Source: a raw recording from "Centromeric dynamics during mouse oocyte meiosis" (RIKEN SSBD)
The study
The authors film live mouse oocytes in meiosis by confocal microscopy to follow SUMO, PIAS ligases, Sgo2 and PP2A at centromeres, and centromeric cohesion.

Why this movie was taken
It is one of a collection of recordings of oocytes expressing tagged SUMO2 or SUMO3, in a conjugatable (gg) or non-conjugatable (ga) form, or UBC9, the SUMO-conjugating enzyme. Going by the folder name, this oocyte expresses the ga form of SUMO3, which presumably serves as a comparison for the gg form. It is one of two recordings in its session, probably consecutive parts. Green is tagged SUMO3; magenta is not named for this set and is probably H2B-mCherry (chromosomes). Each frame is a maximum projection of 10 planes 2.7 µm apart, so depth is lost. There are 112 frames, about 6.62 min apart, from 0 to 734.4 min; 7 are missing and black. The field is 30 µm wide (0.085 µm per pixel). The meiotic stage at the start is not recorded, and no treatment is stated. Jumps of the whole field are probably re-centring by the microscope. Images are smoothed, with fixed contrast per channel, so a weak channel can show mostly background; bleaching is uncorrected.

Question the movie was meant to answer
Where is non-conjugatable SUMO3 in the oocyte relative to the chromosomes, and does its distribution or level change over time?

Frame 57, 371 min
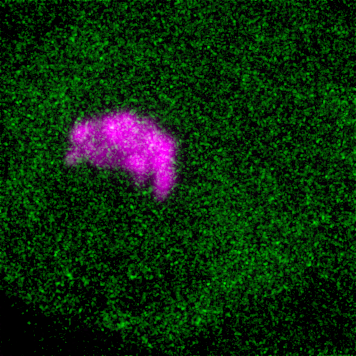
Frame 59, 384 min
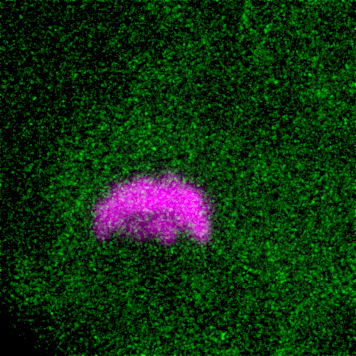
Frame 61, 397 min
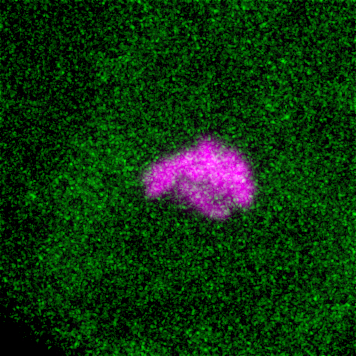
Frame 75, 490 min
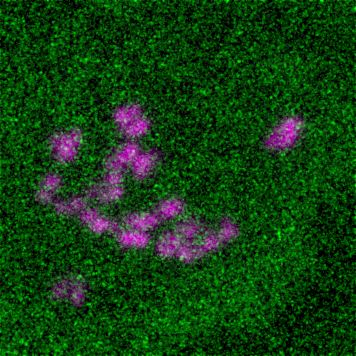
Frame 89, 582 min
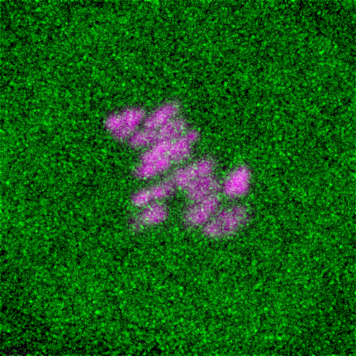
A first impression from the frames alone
Dyads scatter farther than the meiosis I set ever did before they congress. Seen: the compact mass breaks up from about 430 min, spreads over about 27 by 20 µm at 476 min, and is regathered by 503 min. The meiosis I set reached about 23 µm at most. The break-up is uneven: at 457 min one block is still packed while others already lie many micrometres away. Inference: meiosis II starts from an actively dispersed state and does not inherit alignment. Spindle elongation, loss of a chromosome-clustering factor or an effect of the construct could each explain it. The notes report a similar dispersal in another SUMO3ga oocyte, so an effect of this form remains possible.

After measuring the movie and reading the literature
Egg chromosomes spread apart before second alignment
In both mouse eggs filmed through this stage, the packed chromosomes left after the first division spread out along a line about 30 micrometres long and then lined up again, as already described in mouse eggs without a SUMO construct.

The scatter is real, and it was seen in 2 of 2 oocytes that stay in view through this stage. Both express SUMO3ga, so the dataset itself cannot say whether the construct matters, and without a tubulin label or microtubule depolymerisation the cause is inferred.

After the first division the remaining chromosomes form a compact cap about 10 µm wide. Some 95 minutes after anaphase begins it loosens: two dyads leave early, a block stays packed for a few frames, and by frames 72-74 the set is strung over about 31 µm. By frame 77 it is back to 16 µm. Thresholds and edge pieces do not account for this. L11 repeats it, reaching at least 29 µm before it too regathers.

In both oocytes this exceeds that oocyte's own meiosis I extent as filmed (23.4 and 23.2 µm). It is not a general rule: recording began after meiosis I had started, and one of six meiosis I sets in the dataset, filmed from an intact nucleus, reaches at least 30.6 µm. Hull area hardly differs.

The spread is directional. In this oocyte chromosomes are elongated at about 14-35° before, during and after regathering, while the outline turns from about 25° to 112-135°. The set therefore collapses along the direction in which its chromosomes lie, and does not rotate; L11 behaves alike. That fits travel along a spindle axis. The measure is weakly coherent and, during the spread, not independent of outline.

The missing control exists in print. Tracking in 6 mouse oocytes without a SUMO construct showed chromosomes most compact at interkinesis, then moving in parallel toward the poles of a 33 µm spindle, most by 6-7 µm and a few up to 15 µm (PMC6680117). The farthest clump here lies 14.6 µm from the centre, a projected and therefore minimum value.

Two measurements do not match that paper. Break-up comes later in both oocytes, about 95 and 110 minutes against about 80, and the final plate takes about 140-150 minutes to tighten here against 70±20, though only about 50 in L11. Stages were judged by eye. These leave a small effect of SUMO3ga on timing open.

The reader's view that meiosis II starts from a dispersed state is supported by that paper; 'actively' is untested here. A construct effect is not needed for the distance. The source paper was not found. Nothing new is established.

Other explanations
1. Non-conjugatable SUMO3 enlarges, delays or prolongs the scatter (about 6%). For: both oocytes carry it; break-up is late in 2 of 2 and congression slow in 1 of 2. Against: distance matches oocytes without it; L11 congresses fast. Needs an unexpressing or gg oocyte at this stage; none here.
2. Loss of a clustering factor with passive drift, without directed movement (about 4%). For: individualisation comes first (frames 63-67). Against: directional spread that reverses along the same direction in 2 of 2. Clustering loss may still permit the directed movement.
3. Projection, field jump, rotation or polar-body chromatin (about 2%). Projection can only shorten distances within one set, but could add separate polar-body chromatin. Field jumps do not change relative positions. Removing edge pieces leaves 31.3 µm, and chromosome direction does not turn when the outline does.
4. Broken or multipolar spindle. Not excluded without tubulin, but an ordered plate follows in 2 of 2.

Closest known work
PMC6680117 (opened): 3D centromere tracking from anaphase I to metaphase II in 6 mouse oocytes. Same: most compact at interkinesis, break-up, parallel poleward movement with a few chromosomes up to 15 µm from the centre, then congression. Differs: no SUMO construct, 3D, shorter mean timings. It also contrasts this stage with the equatorial belt and slower congression of meiosis I. What is left as new: nothing established; only the later timing in two ga oocytes, without control. PMC11423871 (not opened; abstract opening): repulsion between metaphase chromosomes perpendicular to the spindle axis; other stage and direction.

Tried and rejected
Raw extent with edge pieces (36.7 µm, frame 72) rejected as possibly inflated. My first comparison of spread axis with later plate gave only about 58° in L11 and could not tell collapse from rotation; chromosome direction was measured instead. L6: blurred sets at or outside the oocyte edge, oocyte chromosomes enter only at frames 75-77. L17: anaphase at frames 101-102, still compact at 112. The two '2' movies opened do not continue the '1' movies: they start with intact nuclei.

